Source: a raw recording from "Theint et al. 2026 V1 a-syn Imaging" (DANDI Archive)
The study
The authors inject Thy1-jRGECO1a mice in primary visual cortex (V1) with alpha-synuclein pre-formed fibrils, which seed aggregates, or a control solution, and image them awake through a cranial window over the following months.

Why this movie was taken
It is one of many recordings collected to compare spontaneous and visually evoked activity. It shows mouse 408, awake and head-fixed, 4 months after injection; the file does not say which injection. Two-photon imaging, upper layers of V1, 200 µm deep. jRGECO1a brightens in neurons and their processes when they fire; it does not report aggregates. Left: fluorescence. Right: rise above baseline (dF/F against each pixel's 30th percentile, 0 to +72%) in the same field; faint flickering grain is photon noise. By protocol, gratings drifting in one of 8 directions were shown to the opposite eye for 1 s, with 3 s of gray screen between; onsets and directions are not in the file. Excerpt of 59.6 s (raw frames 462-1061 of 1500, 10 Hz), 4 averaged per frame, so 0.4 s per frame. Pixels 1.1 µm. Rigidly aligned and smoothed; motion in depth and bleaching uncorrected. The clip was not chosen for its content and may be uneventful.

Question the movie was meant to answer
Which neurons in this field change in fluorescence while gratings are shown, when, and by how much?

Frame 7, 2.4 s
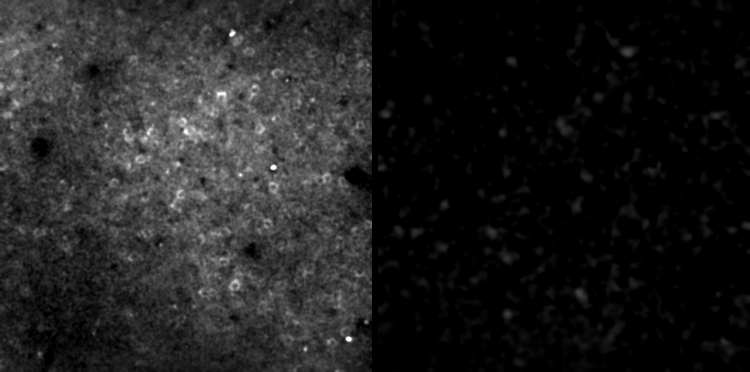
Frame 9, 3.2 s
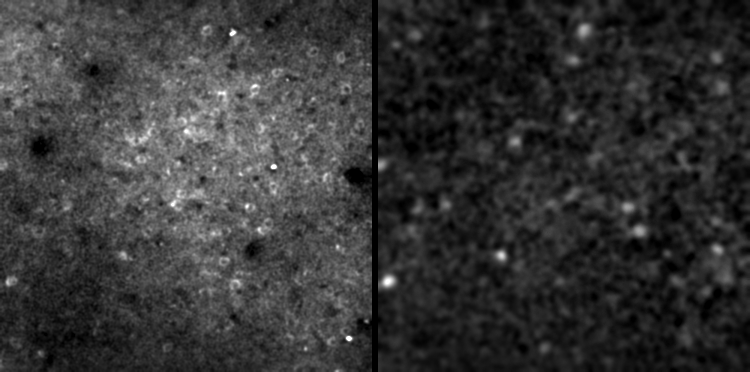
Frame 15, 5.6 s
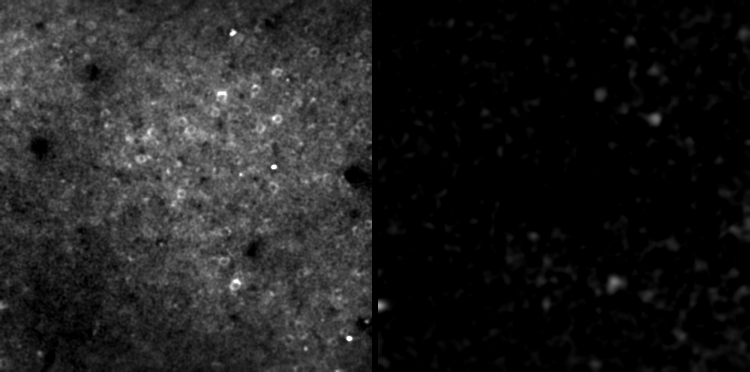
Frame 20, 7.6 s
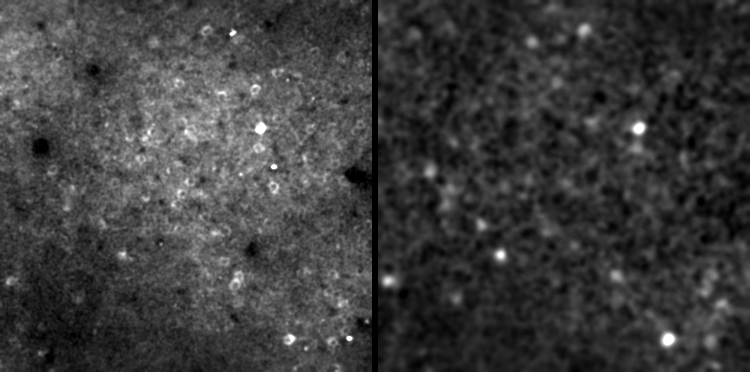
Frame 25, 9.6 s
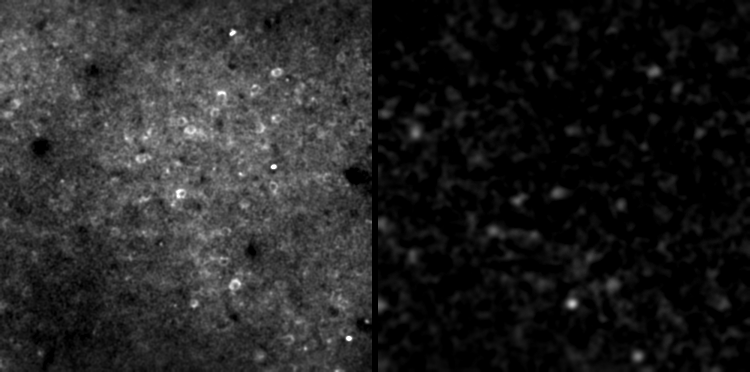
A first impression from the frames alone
Late cells keep tighter time than the shared surge that seems to trigger them. The listed onsets of the ring below the centre, small cell and lower-right ring all fall at 0.8 s modulo 4 s, and the lower-left cell's listed peaks all fall at 1.2 s, within one 0.4 s frame. The neuropil climb starts anywhere from about 2.8 s to 0.0-0.4 s modulo 4 s, and the lower-right edge cell also varies (7.6, 44.4, 51.2, 55.6 s). If the surge marked grating onset and the late cells followed from it, they should be at least as variable. One inference is that the late cells mark a sharp stimulus edge, either the end of the grating or its onset, while the surge mixes in arousal or expectation. Which edge is which cannot be told without stimulus times. Uneven neuropil onset is also harder to time than a compact flare, and cells were selected for regularity.

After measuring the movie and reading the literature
Punctual late cells probably answer the grating itself
In this mouse's visual cortex, three of the four punctual 'late' cells repeat their firing every eight trials, as expected of cells tuned to grating direction, while the sloppier brightening before them shows no such repeat that this short clip could detect, so the late cells are probably the direct response to the grating.

What could not be done comes first: there is no stimulus log and no 10 Hz trace, so the reader's own decisive tests are open.

The observation holds. Four late cells were matched to the reader's list. The ring below the centre rises at 0.6 s in 5 of 5 events, the lower-right ring at 0.6-0.7 s in 4 of 4, the small cell in 4 of 5, and the lower-left cell at 0.5-1.0 s in 11 of 11. Neuropil onset could be timed in only 7 of 15 cycles and spreads with an SD of 0.65 s. Across spots found automatically, an event departs from its own cell's other events by 0.14 s in the late group (72 events, 21 spots) and 0.50 s in the early group (106 events, 39 spots; p 0.0012); a rule without interpolation agrees (0.15 vs 0.46 s, p 0.011). The size is uncertain: averaged frames hide jitter under about 0.2 s, and pooled frame-rule spreads are close, 0.43 vs 0.52 s.

Which group reflects the stimulus? If eight directions come in a fixed order, driven cells should repeat every eight trials. In the main movie 30 of 84 spots responding at 0.8-1.6 s do so (4 expected by chance), against 3 of 86 at 2.8-3.6 s. Three of four named late cells repeat; the lower-left cell, though most punctual, does not, nor does the early edge cell. The same recurrence is present in the other grating movies, weakly at 76 um, and not in the spontaneous one. In all four other grating movies, events inside the recurring window are tighter than the rest by one rule, but in only two of four by the other. The early-then-late order itself did not repeat.

My reading, at about 72%, is that the late cells are the direct grating response, with onset just before 0.4-0.6 s, and that much of the surge falls in gray: recovery from a dip plus ongoing firing, whose timing is naturally loose. The main weakness is power: adding half of the late pattern to the early window went undetected, so weak early tuning, and hence the account of surge as onset and late cells as offset (20%), survives. Neuropil rises at 3.2 and 3.6 s are as large as at 0.4 s. The surge is unlikely to trigger the late cells: 3 of 9 scale with it, and those share the same trials. Arousal or expectation is untested, and some of the climb may be motion in depth, since vessels follow it weakly.

A climb before regular stimuli is known (PMC13496207), as are tuned grating responses. The source paper could not be opened. What remains is a timing contrast in a known kind of response, and a way to recover trial order without a log.

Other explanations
1. Surge = grating onset, late cells = grating offset. For: clusters 1.1 s apart against a 1 s grating; weak early tuning cannot be excluded. Against: 3 of 86 spots recur before the late window; in 3 of 4 other grating movies recurrence begins with the first tight peak. About 20%.
2. Surge triggers late cells. For: mean late response correlates with surge height, r 0.56. Against: 3 of 9 late cells carry it (0.57-0.71), 6 of 9 are -0.31 to -0.04; the three share the same trials (3, 6, 11, 14). About 5%.
3. Frame timing or selection makes the jitter difference. For: pooled frame-rule SDs are close and simulation shows a floor. Against: leave-one-out over unselected spots, two rules. About 10% that it explains most of it.
4. Early spread set by direction. Against: same-direction early pairs no closer (0.42 vs 0.37 s), but only 5 pairs; nearly untested.
Also: locked-versus-unlocked. Much of 'early' is ordinary ongoing firing, which is loosely timed by definition; compatible with the best explanation and makes the jitter contrast less surprising.

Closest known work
Nearest, opened by passages: PMC13496207, awake mice under regular passive stimulation; layer 2/3 stimulus-activated cells and stimulus-inhibited cells that ramp up before the next stimulus, read as relaxation and not prediction. Same: gray-period climb plus a separate stimulus-driven set. Differs: areas PM/VISa, audiovisual stimuli, no event-jitter comparison.
PMC5519560 (opened by passages): V1 neuropil responds to gratings more reliably than cells in amplitude; here onset timing is compared.
PMC10849505 (opened by passages): V1 layer 2/3 cells ramping late in gray, present before training.
PMC7092962, PMC4537103: abstracts in search only.
Left as new: only the jitter contrast in this setting and the recovery of 8-trial order from recordings without a log; no new biology is shown.

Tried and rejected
Common stimulus phase across recordings: not relied on, clips start at arbitrary raw frames. Mixture fits in 76 um and spontaneous unstable, not used. Some first position guesses for named cells were wrong, replaced in a check. Frame-rule run failed on a type error, rerun in 27.
COULD PROCESSING MAKE IT? Single plane, no projection. Averaging 4 frames floors jitter at about 0.2 s and can sharpen a group that falls well inside a frame, so the size of the difference may be inflated; it cannot create 8-trial recurrence. A 4 s cycle is exactly 10 frames, so the 0.4 s grid repeats identically each cycle and adds no scatter. The 60 s excerpt leaves 15 cycles and 7 repeat pairs. dF/F display was not used for measurement; left panel was, with gamma inverted and local background subtracted. Residual axial motion or out-of-focus light: dark vessels and fixed spots follow the field by 1-4% against about 6%, so part of the neuropil climb may not be neuropil firing. The -0.9 sharpness correlation is divided by brightness and uninformative.

